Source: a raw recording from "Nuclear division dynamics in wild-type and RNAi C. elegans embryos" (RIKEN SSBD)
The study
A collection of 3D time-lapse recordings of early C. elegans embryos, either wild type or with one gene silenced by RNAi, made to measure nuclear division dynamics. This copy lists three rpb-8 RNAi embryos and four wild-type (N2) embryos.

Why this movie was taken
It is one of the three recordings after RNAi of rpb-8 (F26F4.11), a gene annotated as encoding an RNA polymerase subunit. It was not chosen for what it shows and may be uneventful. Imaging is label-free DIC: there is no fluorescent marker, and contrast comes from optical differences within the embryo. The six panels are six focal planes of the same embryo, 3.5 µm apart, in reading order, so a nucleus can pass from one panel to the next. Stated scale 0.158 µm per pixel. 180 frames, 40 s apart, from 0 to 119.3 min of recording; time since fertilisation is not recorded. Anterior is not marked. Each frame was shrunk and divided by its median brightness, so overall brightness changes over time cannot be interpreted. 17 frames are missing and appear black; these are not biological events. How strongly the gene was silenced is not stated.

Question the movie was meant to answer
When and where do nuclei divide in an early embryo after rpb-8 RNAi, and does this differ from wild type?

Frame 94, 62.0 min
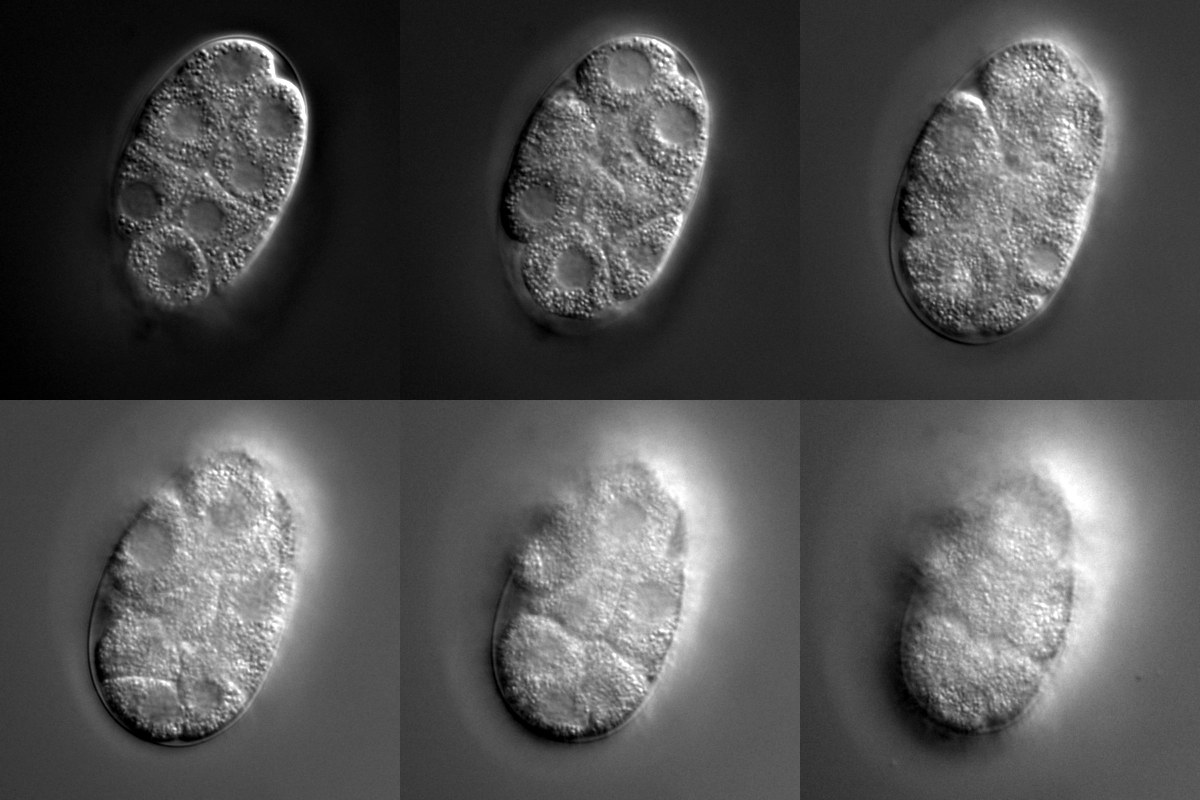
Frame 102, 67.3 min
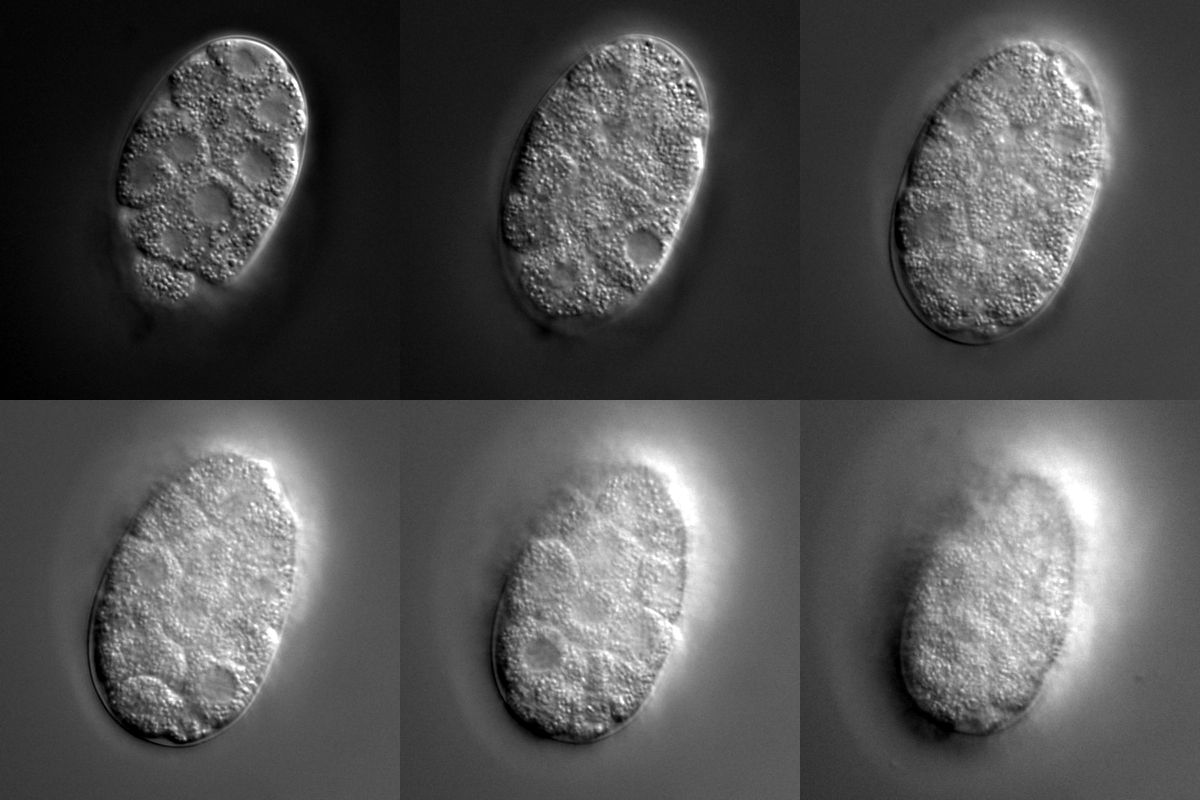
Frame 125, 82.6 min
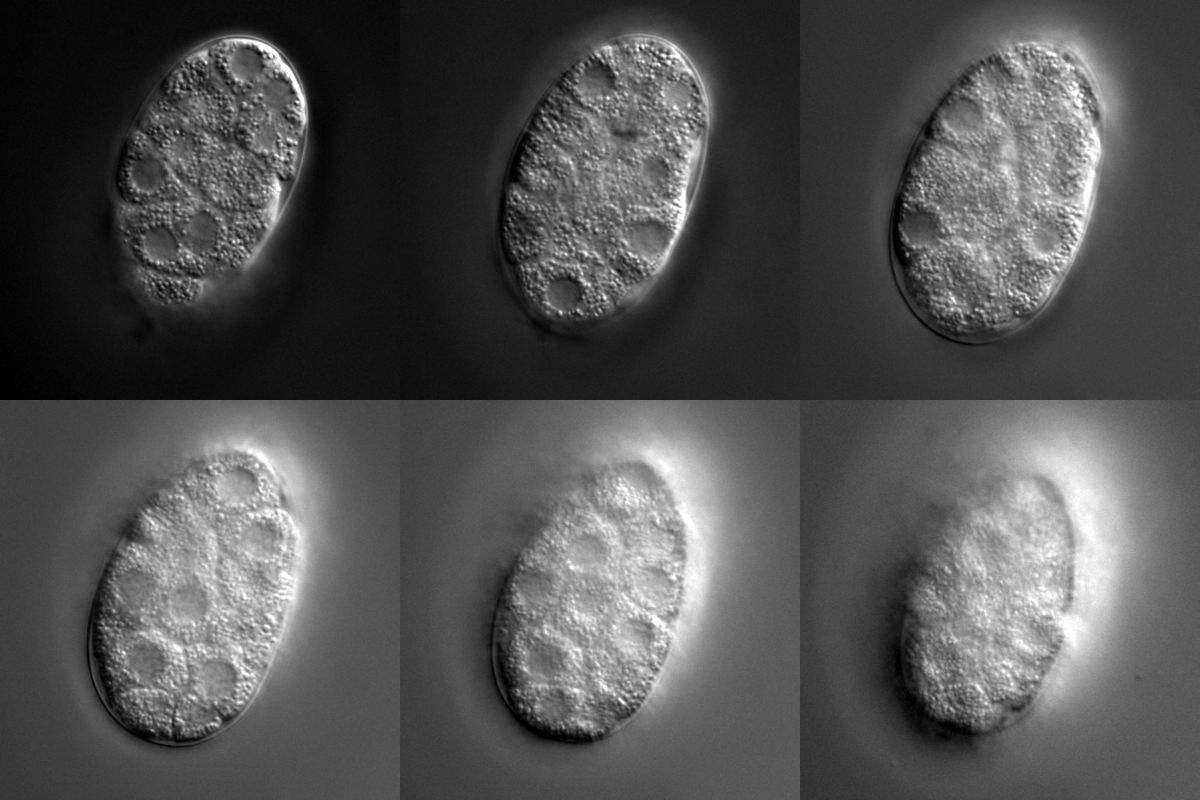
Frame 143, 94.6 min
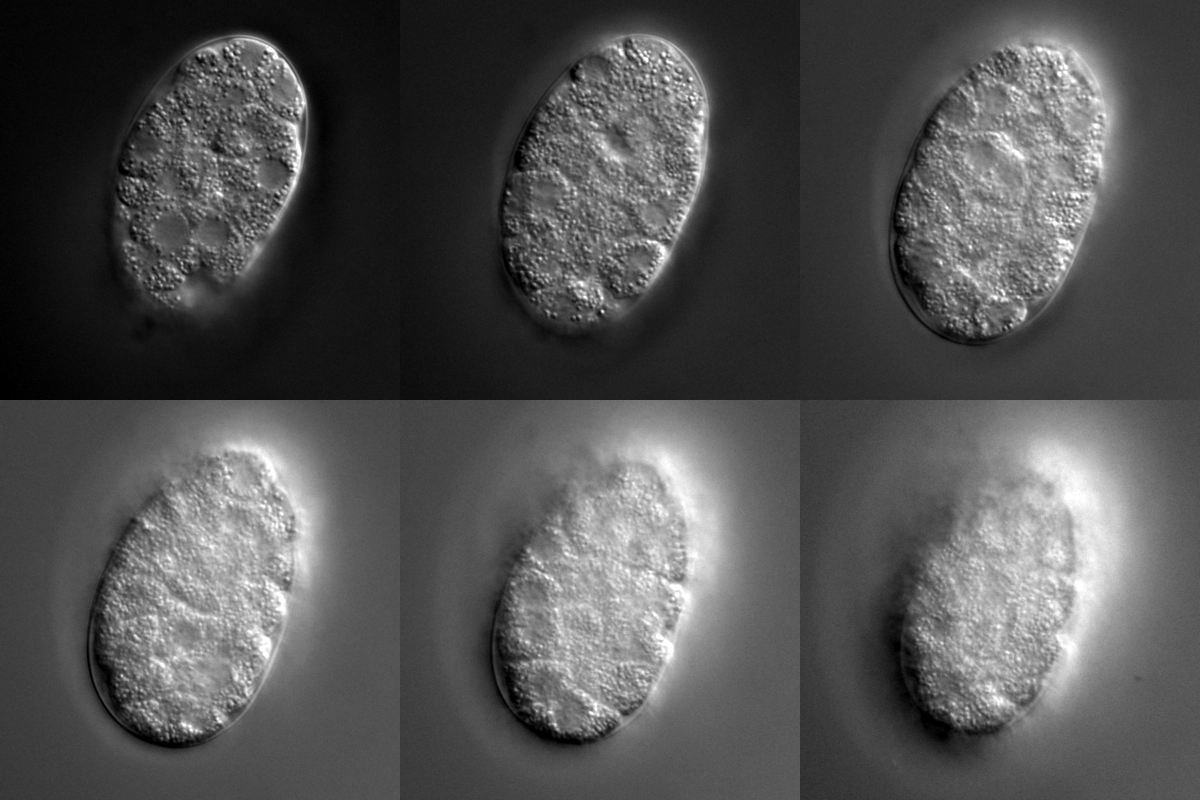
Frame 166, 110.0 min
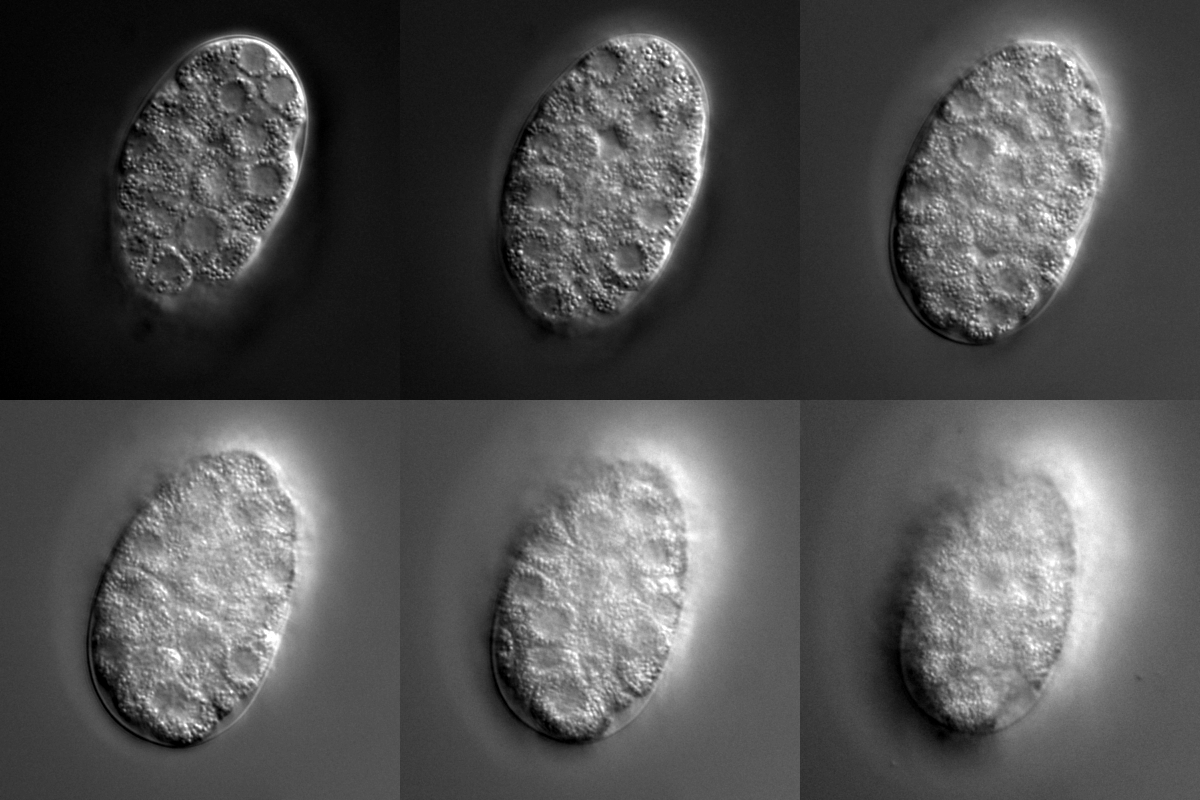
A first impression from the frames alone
Gut precursors divide at the surface without first moving inside. Earlier notes tracked probable Ea at about 5-7 µm and Ep at about 7-9 µm from the embryo outline for over 30 min. Ea then split along the ventral flank, and its probable daughters were still there at 110 min. In three wild-type recordings of the set, probable gut precursors moved inward to about 11-14 µm. Ingression normally precedes this division and needs new transcription, so failed or delayed gastrulation is the clearest departure from wild type. The RNAi cause is inference from one embryo.

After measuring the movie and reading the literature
Gut precursors divide before moving inside
In one of two scorable worm embryos treated to reduce an RNA polymerase subunit, the two cells that should sink inside to make the gut stayed near the surface until they began dividing; the other treated embryo moved them inside normally.

The test this claim most needs came out against a general effect: of two rpb-8 RNAi embryos that could be scored, one shows the defect and one does not. The third RNAi embryo could not be lineaged, and silencing was not measured.

In C. elegans the gut founder cell, E, makes two daughters, Ea and Ep, that normally sink from the ventral surface and divide only after an unusually long cell cycle. I followed EMS to MS and E, and E to Ea and Ep, across all six planes. MS and E divide within about a minute of each other near frame 85. Ea then lies in the second plane on the ventral flank and Ep in the fourth plane, further posterior, as the reader said. Identity rests on position and division order, without a marker.

A nucleus finder and outline mask, checked against positions read by eye, gave depth over time. Ea gained 0.6 µm and Ep 1.1 µm before division. In wild type 030217_02 the gains were 7.4 and 4.2 µm, and in rpb-8 embryo 071016_03 they were 7.2 and 3.5 µm, with neighbours closing beneath the cells. The measure is in-plane and ignores vertical distance; the mask is about 2 µm too wide, and the main embryo starts 1-3 µm shallower. These affect absolute depth but would not readily erase a 4-7 µm movement. No projection or averaging over time was used; black frames limit timing to a frame or two.

Nuclear contrast dated the divisions. Ea divided about 36 min after E, and Ep, less sharply, about 39 min. In the wild type they took about 41 and 44 min although its MS daughter cycled faster (21 versus 25 min). Relative to MS, lengthening fell from about twofold to 1.5-fold, but this compares one embryo with one, with one tentatively named wild-type MS daughter. In 071016_03 the E-daughter cycle was long (46-48 min), against a shared RNAi effect.

I did not see either division directly, and links after frame 145 are unreliable, so daughters remaining outside at 110 min is unproven; late entry is possible.

Gastrulation failure after RNA polymerase II depletion is already in print: 92.5% with ama-1(RNAi) (PMC4991786). Endoderm precursors exposed at their next division is the standard gastrulation-defective definition (PMC10081768). I found no rpb-8 report, and the record describes no phenotype.

What is seen is one embryo whose two gut precursors did not ingress before dividing. Its cause is untested: partial loss of zygotic transcription and an unrelated failure are both live options. Lineaging 071016_01 and the remaining wild types, more embryos, and an end-1 or end-3 reporter would decide.

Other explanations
1) Failure unrelated to RNAi (mounting, compression, damage, batch). For: 1 of 2 RNAi embryos, and the main embryo's MS cycle is slower (25 versus 21 min). Against: divisions proceed in order and Ea's cycle is shorter, not slower. About 33%.
2) Mis-lineaging. For: label-free, 3.5 µm planes; E and MS divide within ~1 min of each other. Against: division order, position, and a cycle longer than that of MS daughters fit Ea/Ep. About 8%.
3) Artefact of in-plane depth or orientation (vertical distance is ignored and the start depth is lower here). Against: the same measure gives +3.5 to +7.4 µm in two other embryos; Ea is visibly next to the outline. About 5%.
4) Full change of E fate to MS or C. For: relative shortening. Against: the cycle is still ~1.5 times that of MS daughters; no marker. About 10%, as a variant of the main reading.
5) Delay, with ingression after division. Cannot be excluded after ~f145.

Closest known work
Nearest: PMC4991786 (passages opened): ama-1(RNAi) and sig-7(RNAi) cause gastrulation failure in 92.5% and 86.15% of embryos. Same: Pol II subunit depletion, failed internalisation. Differs: scored by P4/Z2/Z3 position in fixed embryos, another subunit, no Ea/Ep timing. Left as new: only live Ea/Ep depth and timing under rpb-8 RNAi, in one embryo and not repeated.
PMC10081768 (passages opened): defines the Gad phenotype as Ea/Ep failing to fully internalise, with exposed surface at the next division. Same readout in DIC movies; other genes (for example afd-1, 25%, subtle).
PMC3583717 (passages opened): normal Ea/Ep internalisation; no polymerase depletion in the passages read.
PMC3276164 (not opened): ama-1 reduced-function alleles; abstract only.

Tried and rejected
Needed but not run: lineage of 071016_01 and of the remaining wild types (picture limit; blind tracks gave no secure identities); direct view of the Ea and Ep divisions and their daughters; 3D depth including the vertical axis; silencing level and end-1/end-3 reporter (not in the data). Rejected: mask depths as absolute values; MS division time in 071016_03 (contrast too low), so no cycle ratio there; post-division links as proof of daughter position.

